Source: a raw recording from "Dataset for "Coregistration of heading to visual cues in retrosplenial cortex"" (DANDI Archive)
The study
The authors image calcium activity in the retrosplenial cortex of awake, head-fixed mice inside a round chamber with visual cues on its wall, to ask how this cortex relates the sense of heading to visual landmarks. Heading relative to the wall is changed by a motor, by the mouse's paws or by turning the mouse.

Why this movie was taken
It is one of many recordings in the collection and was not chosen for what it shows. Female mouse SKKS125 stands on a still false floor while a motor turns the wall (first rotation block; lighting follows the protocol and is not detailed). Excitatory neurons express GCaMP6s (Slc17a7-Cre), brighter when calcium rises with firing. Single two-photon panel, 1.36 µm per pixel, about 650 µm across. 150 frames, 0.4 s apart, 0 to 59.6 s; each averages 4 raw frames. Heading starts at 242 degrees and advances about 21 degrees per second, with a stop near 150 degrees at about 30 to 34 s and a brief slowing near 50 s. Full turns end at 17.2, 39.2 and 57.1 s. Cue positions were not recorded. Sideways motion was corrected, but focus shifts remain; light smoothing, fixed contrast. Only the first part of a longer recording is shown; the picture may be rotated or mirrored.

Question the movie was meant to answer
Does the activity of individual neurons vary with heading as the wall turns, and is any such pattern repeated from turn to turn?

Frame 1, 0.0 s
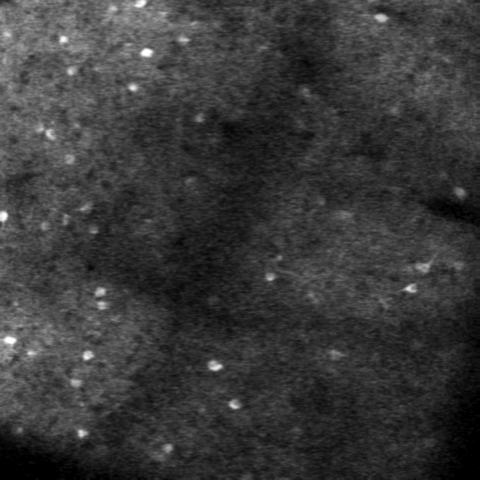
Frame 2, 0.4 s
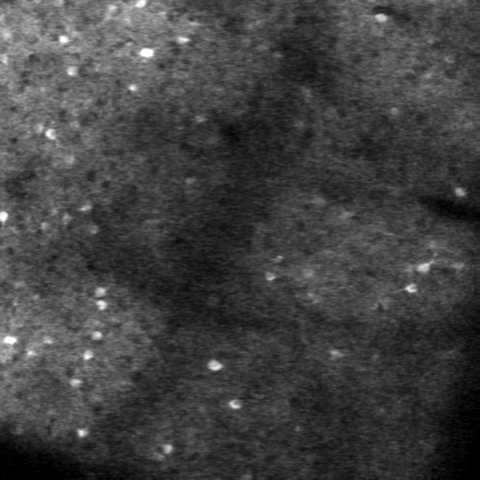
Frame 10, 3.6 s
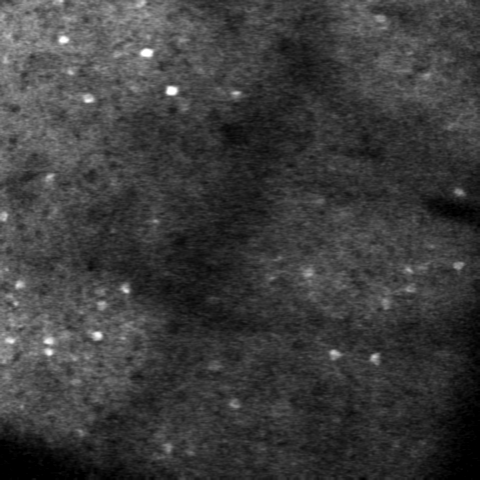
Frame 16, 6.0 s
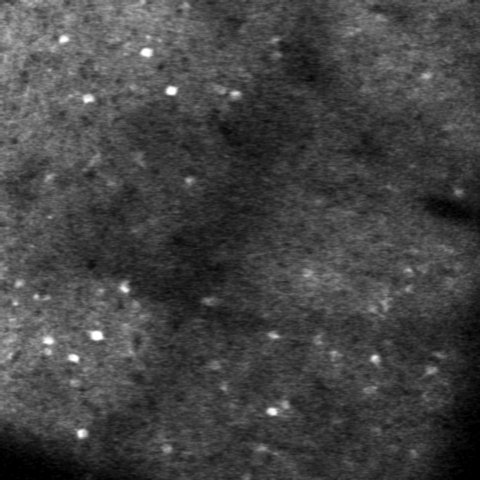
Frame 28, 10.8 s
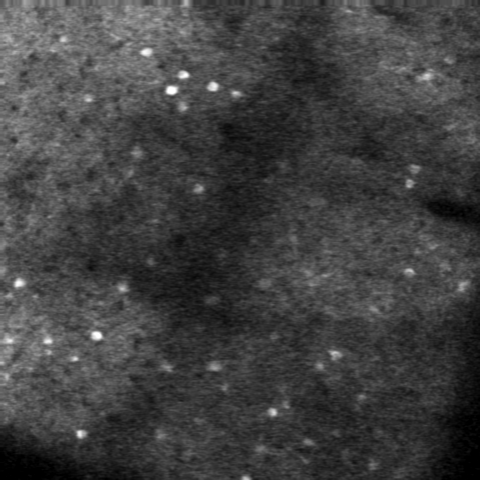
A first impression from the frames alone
The set of cells lit in the first second largely goes dark, then much of it returns from about 32 s and is mostly present from 49 to 60 s. Seen: at 0.0 to 0.4 s about seven somata are lit at fixed positions. Most fade by 1.6 to 5 s and are weak or invisible for much of 10 to 27 s. Somata at the same positions return: the edge soma by 28.8 s, several at 32 to 34 s, one small soma near 40.8 s, and the crescent at 42.4 s and again from 50 s. They are not tied to one heading, because the first return to 242 degrees at 17.2 s shows almost none of them. The notes report that similarity falls with time lag, but averaging over all pairs of times would hide a return by the first few frames. Inference: the system may have left and re-entered one state. Either a co-active ensemble shares slow drive, or the focal plane moved away early and came back during the stop. The fast early loss and the known drift at 31 to 32 s make depth a strong rival.

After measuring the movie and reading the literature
A few early-lit cells light again later
In one mouse watching a rotating wall, ten of 26 nerve cells that were lit at the start and then went dark were lit again in the last ten seconds, but most of the 26 were not, a small change of focus has not been excluded, and none of five other recordings showed a significant return.

First, what came out against the claim or could not be run. There is no z-stack and no pupil or movement record, so neither depth nor shared drive can be settled. The regional excess does not survive correction for quadrant and window (p=0.073), and no other movie repeats it (0 of 5).

What is seen: of 50 somata lit in frames 1-2, 17 are lit most of the time and 26 go dark until about 27 s. Ten of those 26 are lit for most of 49-60 s, against 24 of 204 equally dark cells; eight of the ten are in the upper-left. Five of the seven named cells behave as described; two were not steadily dark. At 32-44 s there is no excess (7/26, 8.6 expected after matching), and counting either window there is none (11/26, 12.5 expected). Whole-field brightness-matched p at 49-60 s runs from 0.26 to 0.01 with threshold. Similarity to the first frames ends at 0.38 in the upper-left and 0.22 over the field, persistent cells removed. This is a partial return.

Heading does not explain the missing first turn: none of the 26 is active at the 17.2 s pass, and the range 120-240 degrees is silent in turn 1 but active later. Yet from 28 s the returners are more active near 242 degrees, as are other late-active cells, so late firing does depend on heading.

Depth remains a live rival. Over the whole field, texture at 0 s matches late frames hardly better than 10-27 s (0.603 against 0.593), which fails the reader's own refutation criterion. But around four returners it matches better late in 4/4, around 12 non-returners it does not, the last 6 s match better, and a slow texture component shifts as cells return. Neuropil activity could cause this too.

The clip is the first minute of a longer recording; excerpting makes 'returns' rest on one instance. Four-frame averaging and smoothing could not create 20-second silences, but rigid registration leaves focus shifts in, and single-plane imaging could turn them into loss and return. Fixed contrast limits nothing in the counts beyond rare saturation.

The best account, at about 50%, is slow change in which cells are active, of a kind known from infraslow recordings in frontal cortex (PMC6458908). The passages of the source paper that I read average over turns and do not describe this. The step to one re-entered ensemble state is not shown.

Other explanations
1. Small focal shift that left and returned: about 30%. For: around the four returners with enough soma-free texture, resemblance to 0 s is higher at 49-60 than at 10-27 s in 4/4 (0.050, CI 0.02-0.08), while around 12 non-returners it is 0.005 (CI -0.03 to 0.04); 54-60 s is better over all tiles (0.031, CI 0.01-0.06; upper-left 0.038); upper-left 38-44 s 0.041 with CI touching 0; upper-left texture 0.674 at 32-44 against 0.643 at 10-27 s; texture PC1 steps down at about 27-33 s, when half of the returners start. Against: whole field 0.603 against 0.593; 49-54 s shows no tile difference; PC1 puts 0 s nearer 10-27 s; no drop in adjacent texture similarity at 27-33 s (0.86 against median 0.87). Neuropil activity can mimic texture change.
2. Chance recurrence of bright, often-active cells, helped by choosing a region: about 20%. Brightness matching and region correction weaken the effect. Other reference times in the same movie also show returns in a window 24-36 s later (9/31 at about 1 s; 3/25 and 3/15 at about 20 and 23 s), though 0 at about 6-17 s.
3. Heading alone: rejected. 0/10 returners and 0/26 gone-dark cells are active at the 17.2 s pass through 242 degrees, against 6/10 at 39.2 s and 9/10 at 57.1 s (the last lies inside the selection window). But from 28 s on, returners are more active near 242 degrees than far from it (difference 0.37, shift p=0.01); other late-active cells do the same (0.23, p=0.01). So the reader's 'not tied to one heading' is right for turn 1 but too strong for later.
4. Start-up event: early loss is not exceptional by survival, 0.39 against median 0.46, though population correlation ranks low at the start of this clip and of 16005734 (5/65, 4/65). Frame 1 is dimmer.
5. Sideways drift, saturation, bleaching: 0.3 px or less at sampled frames, <0.1% saturated, no fall in mean.

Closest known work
Nearest opened: PMC6458908 (Okun 2019, passages): mouse frontal neurons change rate over tens of seconds, largely with pupil-indexed arousal, differing between cells. Same: slow, cell-specific change in awake head-fixed mice. Differs: electrophysiology, other area, no return of an early set.
PMC8376248 (opened in passages): visual-cortex ensembles reactivate within and across sessions. Differs in area, ensemble definition and time scale.
PMC8853659 (opened in passages): human MEG, general only.
Not opened: PMC7318612 (abstract, a check, z-motion artefacts in behaving animals); PMC5557927, PMC11316801 (abstracts, checks, retrosplenial ensembles and coding stability).
Left as new: at most that ten of 26 cells in one retrosplenial field returned within a minute.

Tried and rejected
- Z-scored similarity over 611 loose detections showed almost no return (0.05); the visible return depends on stricter detection and unscaled activity.
- Overlap of the whole first set with late epochs (25 against 9.2) rejected: persistent cells also overlap at 10-27 s.
- Raw Fisher p=0.001 weakened by brightness matching and region correction.
- Spread of onsets as evidence against a focal jump: withdrawn. Five of ten returners start at 27-33 s, as do 24/42 other cells.
- Pairwise correlation of returners (0.63; 0.27 after 30 s) not used, because they were selected on activity.
- Texture 'does not favour late frames' as full refutation of depth: withdrawn after the local test.

